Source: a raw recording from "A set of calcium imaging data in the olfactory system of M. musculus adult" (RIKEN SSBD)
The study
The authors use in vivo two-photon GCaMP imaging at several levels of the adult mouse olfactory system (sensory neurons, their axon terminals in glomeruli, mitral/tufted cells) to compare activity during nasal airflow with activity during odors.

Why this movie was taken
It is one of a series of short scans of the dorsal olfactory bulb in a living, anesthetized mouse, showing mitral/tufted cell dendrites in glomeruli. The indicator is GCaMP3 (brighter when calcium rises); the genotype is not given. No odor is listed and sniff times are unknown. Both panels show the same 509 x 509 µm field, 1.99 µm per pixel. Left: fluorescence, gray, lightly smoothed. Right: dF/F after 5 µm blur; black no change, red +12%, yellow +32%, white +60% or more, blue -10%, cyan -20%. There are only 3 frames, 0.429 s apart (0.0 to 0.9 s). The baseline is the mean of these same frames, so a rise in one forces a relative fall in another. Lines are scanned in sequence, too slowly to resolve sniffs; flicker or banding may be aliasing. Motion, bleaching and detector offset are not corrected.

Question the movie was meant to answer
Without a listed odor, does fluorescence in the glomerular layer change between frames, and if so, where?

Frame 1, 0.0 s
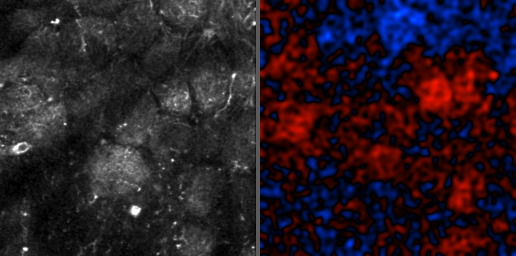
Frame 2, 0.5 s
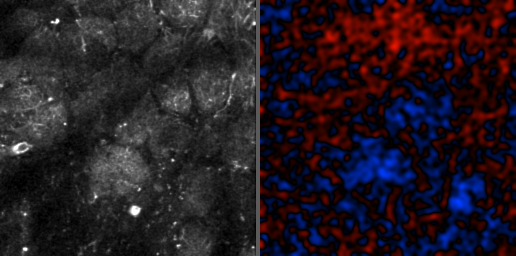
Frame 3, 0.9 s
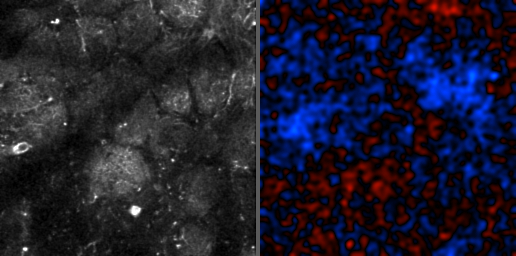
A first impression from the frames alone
Adjacent glomeruli on the same lines fall with different time courses. Seen: both are above their means at 0.0 s and below at 0.9 s. The compact one loses about two thirds of its drop by 0.5 s (about 14%, then 7%), while the neighbour loses only about a third (about 5%, then 11%). A darker gap on those lines loses about 5% overall and nearby labelled tissue stays within about 1%. Inference: shared line timing and uniform bleaching cannot produce this difference, so the two receptor channels may differ in airflow sensitivity, breathing phase or decay. Known: mitral/tufted cells of different glomeruli can prefer different respiratory phases.

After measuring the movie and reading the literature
Neighbouring smell glomeruli dim at different times
In one three-picture scan of a mouse's olfactory bulb, two neighbouring glomeruli recorded by the same scan lines dim with different timing, probably because each has its own ongoing activity, but three pictures cannot show whether breathing phase is the reason.

First, what is missing: breathing was not recorded, this pair was scanned once for three frames, and no second plane or calcium-insensitive marker exists. So phase, airflow sensitivity and decay cannot be told apart here. A test that might have supported fixed phase, in a faster movie, came out against it.

Each glomerulus gathers sensory axons of one receptor type (established); its mitral/tufted dendrites carry GCaMP3. In one pair of one movie, the compact glomerulus falls 13.6% by the second frame and 19.3% by the third; its neighbour on the same lines falls 6.0% then 17.3%. The first has lost 69% of its drop by frame 2, the second 35%, with separate intervals. Box shifts, background subtraction and motion checks do not remove this, and shared lines exclude scan timing. However, the gap between them falls 17% and dim tissue above 24%, so out-of-focus light contributes, and large same-line differences are common in the field (7.6% of 951 box pairs meet both thresholds).

Is such a difference expected? In strip 08, sampled at the same interval on matched lines, 10 of 10 glomerulus pairs show it in 13-24 of 106 triplets, against 0-2 if both shared one waveform. So ordinary ongoing activity, differing between glomeruli, is enough. Three of five glomeruli there follow a steady 2.9 Hz, breathing-like rhythm. A 0.429 s frame steps about a quarter of such a cycle each time and could make a false slow fall (arithmetic). In the compact glomerulus the second step varies strongly along scan lines, as a fast signal would.

But the neighbour shows no resolved line gradient, pairs including a non-rhythmic glomerulus differ just as often, and the phase offsets first measured in strip 08 shrink to -8 and -7 degrees, not distinct from zero, when lines are matched. Fits to three frames accept several frequencies and the whole-field fit fails its controls. The 43-degree lag between the pair depends on assuming the rhythm.

I therefore keep glomerulus-specific ongoing activity (about 85%), give an aliased breathing rhythm as its main part about even odds, and a fixed phase offset about 20%. Cause and receptor identity are untested. Sniff-locking without odor, with a spread of glomerular phases, is published (PMC7378796), and airflow-related glomerular differences too (PMC13116878). The probable source paper could not be opened. The finding is real but ordinary; a fast strip across both glomeruli with respiration would settle its cause.

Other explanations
(a) Slow spontaneous events or amplitude changes from cycle to cycle, differing between glomeruli, without fixed phase: included in the 85%, about 35%. For: slow peaks in g2 and g3 at 0.3-1.6 Hz; non-rhythmic pairs also differ; N lacks a line gradient. Against: the line gradient in C, though spatial variation within C could also give it.
(b) One shared calcium waveform distorted by out-of-focus light, depth change or bleaching: about 12%. For: the gap (-17%), dim strip above (-24%) and a thin process beside N (-24% with a flat ring) fall too; no calcium-insensitive marker exists on these lines. Against: lateral shift at most 0.1 px, background subtraction enlarges the difference, fine-structure correlation 0.79-0.91 with contrast falling about as brightness does. A depth change cannot be tested in one plane.
(c) Noise: about 3%; P(C>N)=1.0.
(d) Line timing or banding shared by both: excluded for the C-N difference, because lines are shared; it can shape each curve.

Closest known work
Nearest opened: PMC7378796 (passages): two-photon GCaMP6f in anesthetized mice; baseline sniff-locking in most OSN glomeruli (90.2% by inhalation-triggered average), with a distribution of peak times and preferred phases, and different phases for mitral and tufted cells. Same: glomeruli with differing ongoing time courses, no odor needed. Different: OSN terminals and M/T somata, many sniffs, breathing recorded. Nothing beyond it is left as new except this single unrepeated M/T glomerulus pair.
PMC13116878 (opened, passages): glomerulus-specific resting activity affected by nasal airflow; awake, basal level, not phase.
PMC6597857 (opened, passages): diverse M/T inhalation-linked latency and duration; mainly odor, clean-air responses rare.
PMC3610170 (opened, passages): sniff-linked M/T glomerular signals with GCaMP2; mainly odor.
Iwata et al. 2017 Neuron: likely source, not opened.

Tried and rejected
Phase offsets between strip 08 glomeruli: lost when lines are matched. Whole-field line-time fit: maxima at 0.9 Hz (R2 0.47) and 2.9 Hz (0.36), rolled controls up to 0.51, block-permuted 95% 0.42. Frequency from three frames: ambiguous. Calcium-insensitive marker on the C and N lines: none found. Lateral motion and saturation checked in the main movie, motion and repeated frames in the strips: they do not explain it. Not possible here: respiration trace, naris occlusion, depth series, repeat of this pair. The movie is an excerpt of 3 frames; the display dF/F uses their own mean, so I used fluorescence directly. Gamma, light smoothing and 8-bit clipping can change sizes of change, more so in dim areas, but not easily the opposite step pattern of two bright glomeruli.

